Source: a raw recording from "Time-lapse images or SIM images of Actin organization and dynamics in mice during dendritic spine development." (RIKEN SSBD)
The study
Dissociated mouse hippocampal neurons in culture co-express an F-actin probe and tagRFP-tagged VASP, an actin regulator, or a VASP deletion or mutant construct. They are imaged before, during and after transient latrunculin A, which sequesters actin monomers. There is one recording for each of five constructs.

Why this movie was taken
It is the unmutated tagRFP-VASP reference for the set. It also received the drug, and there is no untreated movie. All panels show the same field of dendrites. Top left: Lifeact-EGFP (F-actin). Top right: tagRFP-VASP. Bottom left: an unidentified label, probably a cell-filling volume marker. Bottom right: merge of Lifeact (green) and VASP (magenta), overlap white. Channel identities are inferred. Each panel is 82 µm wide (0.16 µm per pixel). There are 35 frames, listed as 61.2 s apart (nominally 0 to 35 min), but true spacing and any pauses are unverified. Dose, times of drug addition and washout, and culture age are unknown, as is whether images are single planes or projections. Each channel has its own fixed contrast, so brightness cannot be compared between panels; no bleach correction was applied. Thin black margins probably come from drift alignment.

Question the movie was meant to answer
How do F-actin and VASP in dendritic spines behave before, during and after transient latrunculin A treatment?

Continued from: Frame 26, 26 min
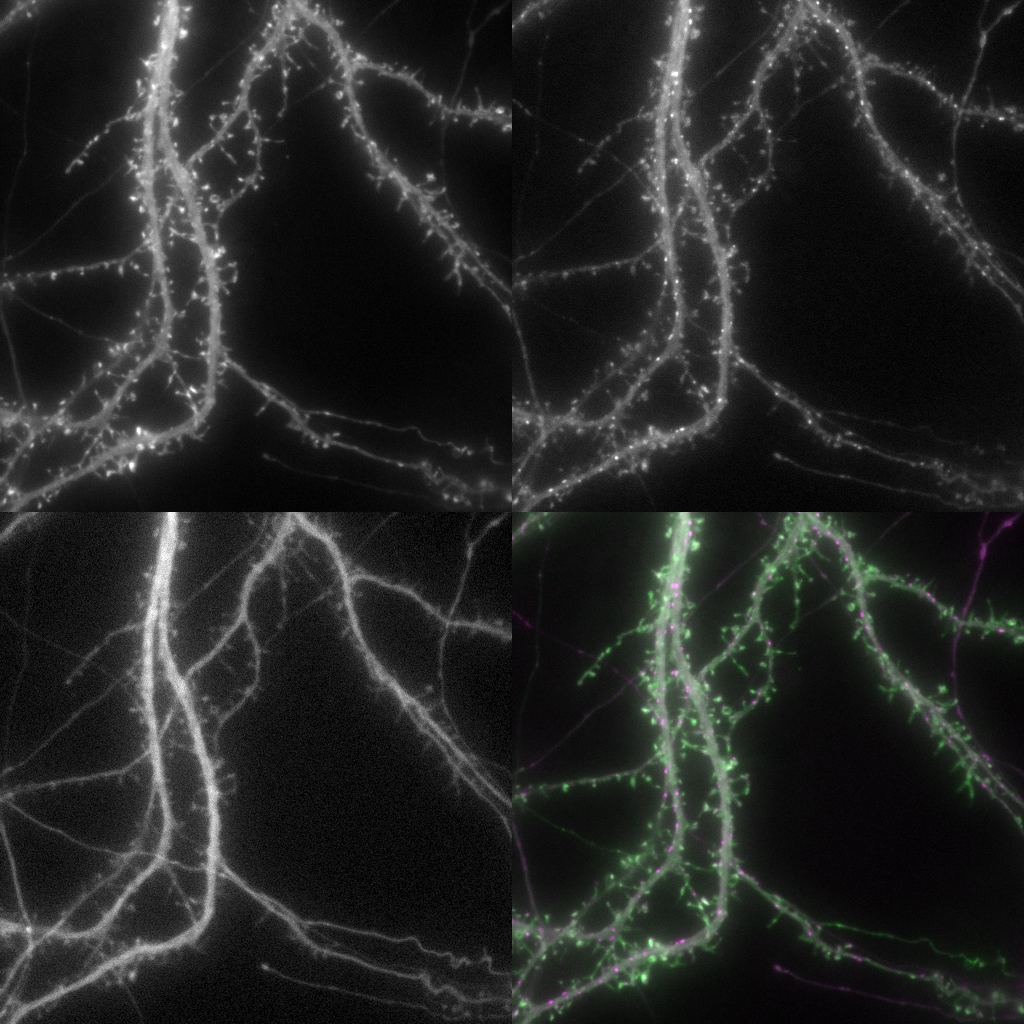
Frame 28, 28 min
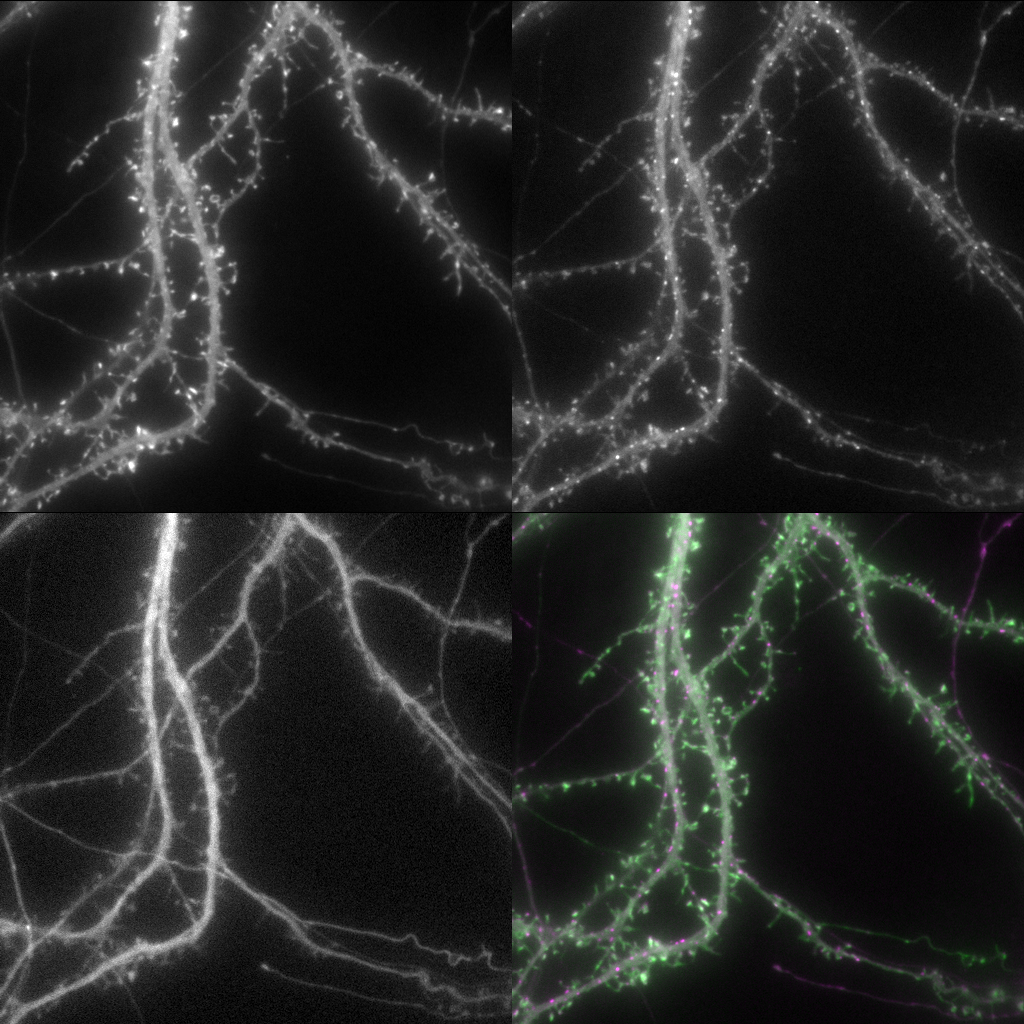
The spines hold their recovered steady state, with actin turning over locally rather than rising or falling across the dendrites. Lifeact remains concentrated in heads and short protrusions, but individual sites fluctuate from minute to minute. One head between the paired dendrites recovers from a dip at 26 min to the intensity it had at 23 to 25 min, and a broad, lobed head on the separate dendrite becomes more compact and slightly brighter. A filopodium farther along that dendrite reaches about 6 µm, a length it had also reached at 22 min, so it is fluctuating rather than growing steadily. These changes fit local differences in filament assembly, disassembly and membrane protrusion, although a small tilt or focus shift could account for some of them.

VASP in protrusions sits slightly above its pre-drug level, and its shaft spots largely persist. Any contribution to this ongoing remodelling therefore needs no clustering as strong as that seen when regrowth began; the modest, presumably exchanging pool could suffice.

The distal neurites remain buckled and show no sign of straightening, even though their kink has come back to within about 2 µm of where it started, so restored spine actin has not been accompanied by recovery of their original shape.

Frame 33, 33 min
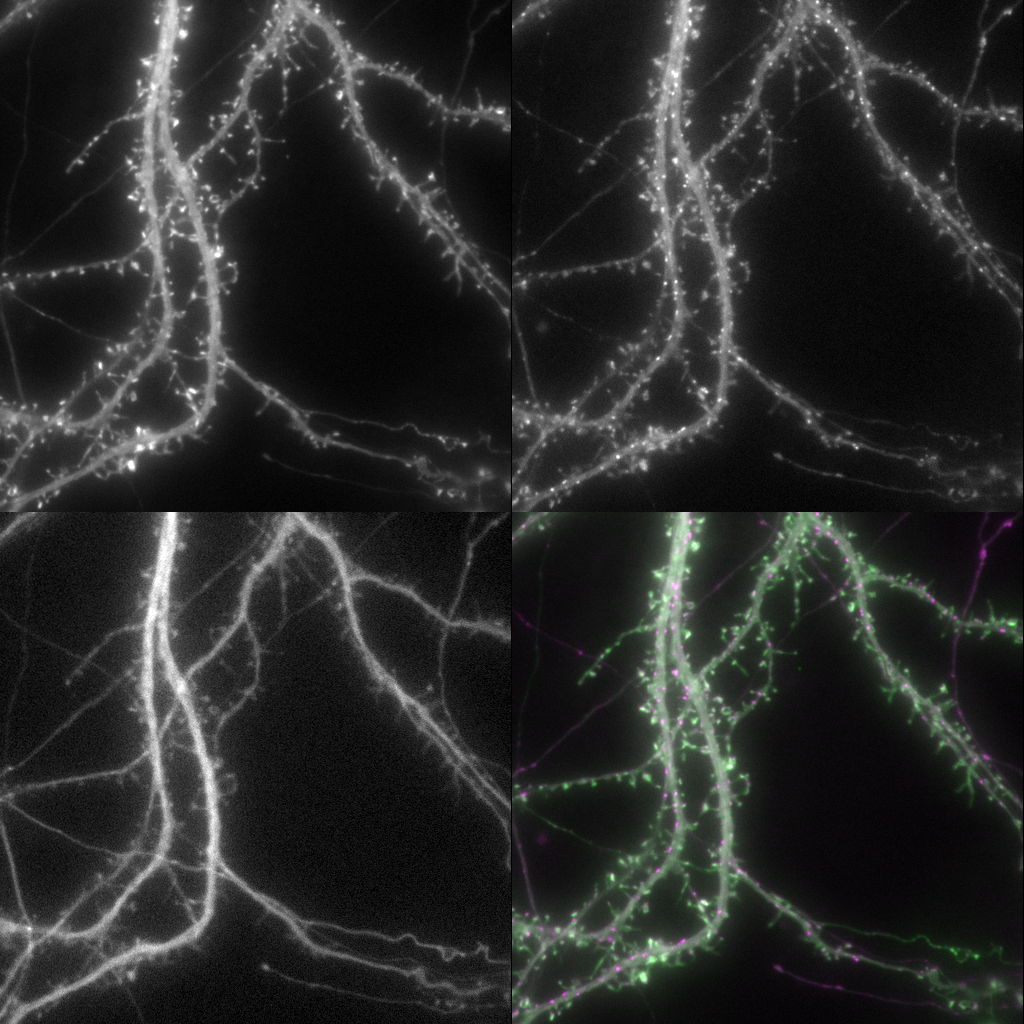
The spines keep their recovered actin, and VASP stays modestly enriched in their protrusions alongside it. Lifeact remains concentrated in heads and filopodia while individual sites keep remodelling: a head on the inner side of the paired dendrites dims after 29 min, whereas one beside the loop brightens by about 29 to 30 min and stays bright. Local shifts in filament turnover fit these opposite changes.

Apart from a brief dip at 29 min, VASP contrast in protrusions holds at about 10 to 15% above its pre-drug level and overlaps Lifeact in many heads, without the loss of spine actin seen under drug. There is no sudden return: this continues the small upward drift that followed the low at 22 to 23 min. Moderate VASP enrichment can therefore coexist with abundant F-actin, while the strong peak belonged to the start of regrowth. VASP may be exchanging on barbed ends or membrane partners as spines remodel, but slight focus changes are nearly as large as this gain. VASP shaft spots persist.

The distal neurites stay buckled, although their kink has returned to within about 1 µm of its starting position. They therefore probably hold more length between the same points than at the start, and their original shape is not restored.

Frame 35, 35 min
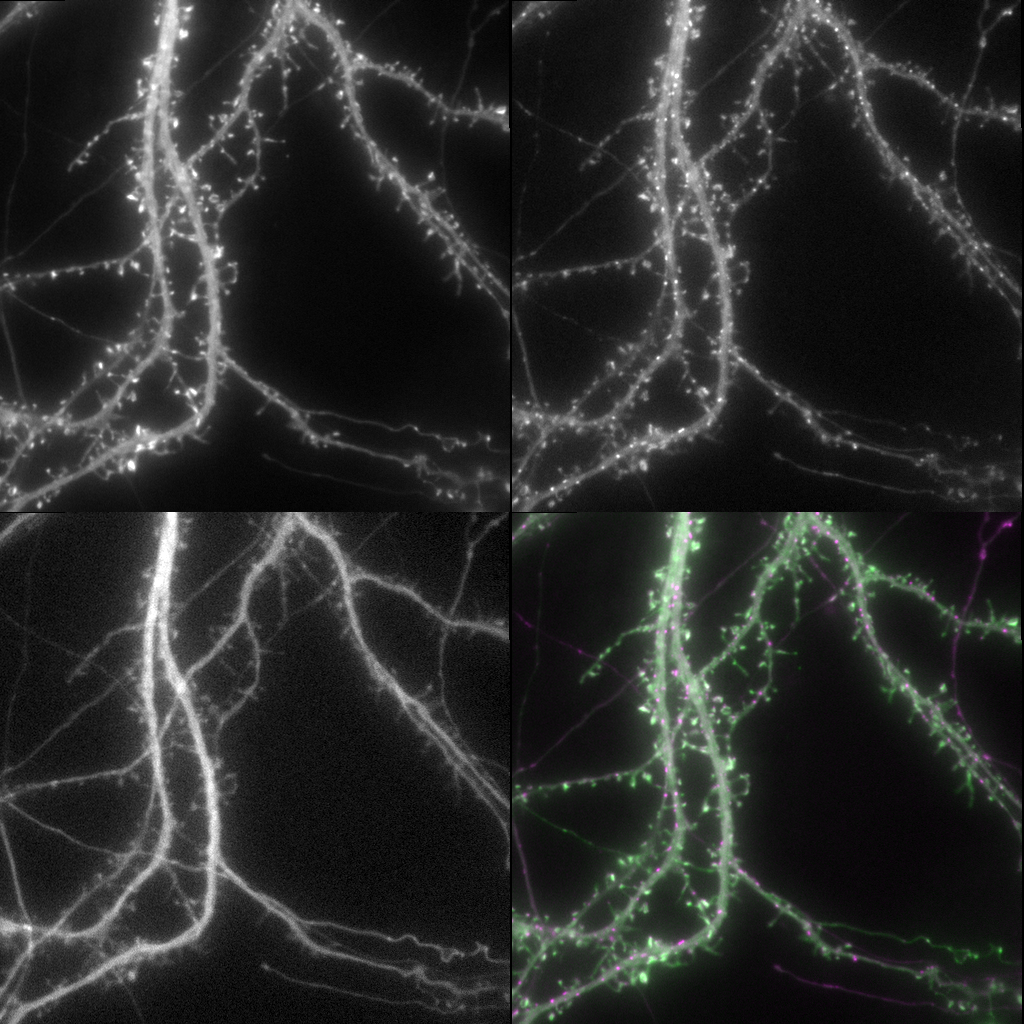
The spines end the recording in the same recovered state: filament assembly and loss stay roughly balanced across the dendrites, with Lifeact concentrated in heads, filopodia and the loop, whose outline can again be followed, and no change from 33 to 35 min beyond small differences between frames.

VASP's modest enrichment in protrusions neither grows clearly nor disperses. Its spots still overlap actin in many heads, so this level has lasted several minutes and is unlikely to be a single-frame focus artefact, though a lasting focus offset is possible. VASP can therefore sit with abundant F-actin, probably on barbed ends or membrane partners, as well as cluster strongly when regrowth begins. Many shaft spots persist without matching Lifeact.

The distal neurites remain buckled, one of them more winding than at the start although its kink lies close to its original position, and the isolated process still ends in a small, faint bulb. Spine actin has thus recovered without visible repair of these shapes. Without an untreated movie, neither defect can be assigned firmly to latrunculin.

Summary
Spines keep their actin enriched by constantly adding monomers to filaments, chiefly at barbed ends; VASP is known to promote elongation there. Latrunculin sequesters monomers, so filaments that disassemble are not replaced. At 0 min, Lifeact is concentrated in spines and filopodia, while VASP is faint there and brighter in shaft spots. Lifeact leaves the spine heads from 3 min and by 4 min resembles the probable volume marker, while protrusion VASP dips only about 15%, little more than the marker. Lifeact stays flat to about 15 min; a field jump at 10 min, shared by all five recordings, suggests washout. Protrusion VASP climbs from 12 min, exceeds its starting level from 15 min and peaks about 30% above it at 18 min, as Lifeact returns. VASP then fades to its starting level by 22 to 23 min and drifts up about 10%, while spine actin stays steady and individual sites remodel. The probable growth cone collapses without respreading. Distal neurites straighten under drug, their kink sliding about 5 µm outward, then buckle from 19 min as it slides back.

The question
The movie answers this partly. Spine F-actin enrichment is lost reversibly: it is present at 0 min, gone by 4 min, still absent at 10 min, returning at 18 min and widespread at 28 and 35 min. VASP does not simply follow it. Its protrusion signal dips slightly as F-actin falls, recovers ahead of Lifeact (12 to 16 min), peaks with the first regrown actin (18 min), then settles near or slightly above its starting level. Strong clustering thus belongs to the start of regrowth, not to actin loss. In the ΔEVH2 and GAB-mutant recordings the construct shows no such lead over Lifeact, which hints that actin binding through EVH2 draws VASP in first. Drug timing is inferred, Lifeact may miss sparse filaments, and there is no untreated control. With one recording per construct, none of this shows that VASP is required for regrowth.

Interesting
1. VASP builds up in protrusions a few minutes before Lifeact recovers there. It could mark sites primed for regrowth, on barbed ends that appear as the drug clears or on membrane partners. The order is clear; the cause is uncertain. Combine barbed-end labelling during washout with acute VASP removal, and score regrowth site by site.

2. Many protrusions and the loop survive about 12 minutes without Lifeact enrichment. About half of the distinct initial actin spots have a regrown spot within 0.5 µm, against about 4% by chance. Adhesion, membrane scaffolds or stable filaments may preserve spine position. Persistence is clear; the support is unknown. Use super-resolution actin imaging during drug, and disrupt adhesion or scaffold proteins before washout.

3. Distal neurites are bent at 0 min, straighten from about 7 min, are almost straight at 16 to 18 min, and buckle from 19 min as spine actin recovers. Lost contraction or anchorage under drug, then recoil or renewed contraction, could explain this; fluid exchange remains possible. The shape changes are clear in the probable volume marker; their cause is not. Repeat with mock exchanges, with myosin II inhibition at washout, and with adhesion labels.

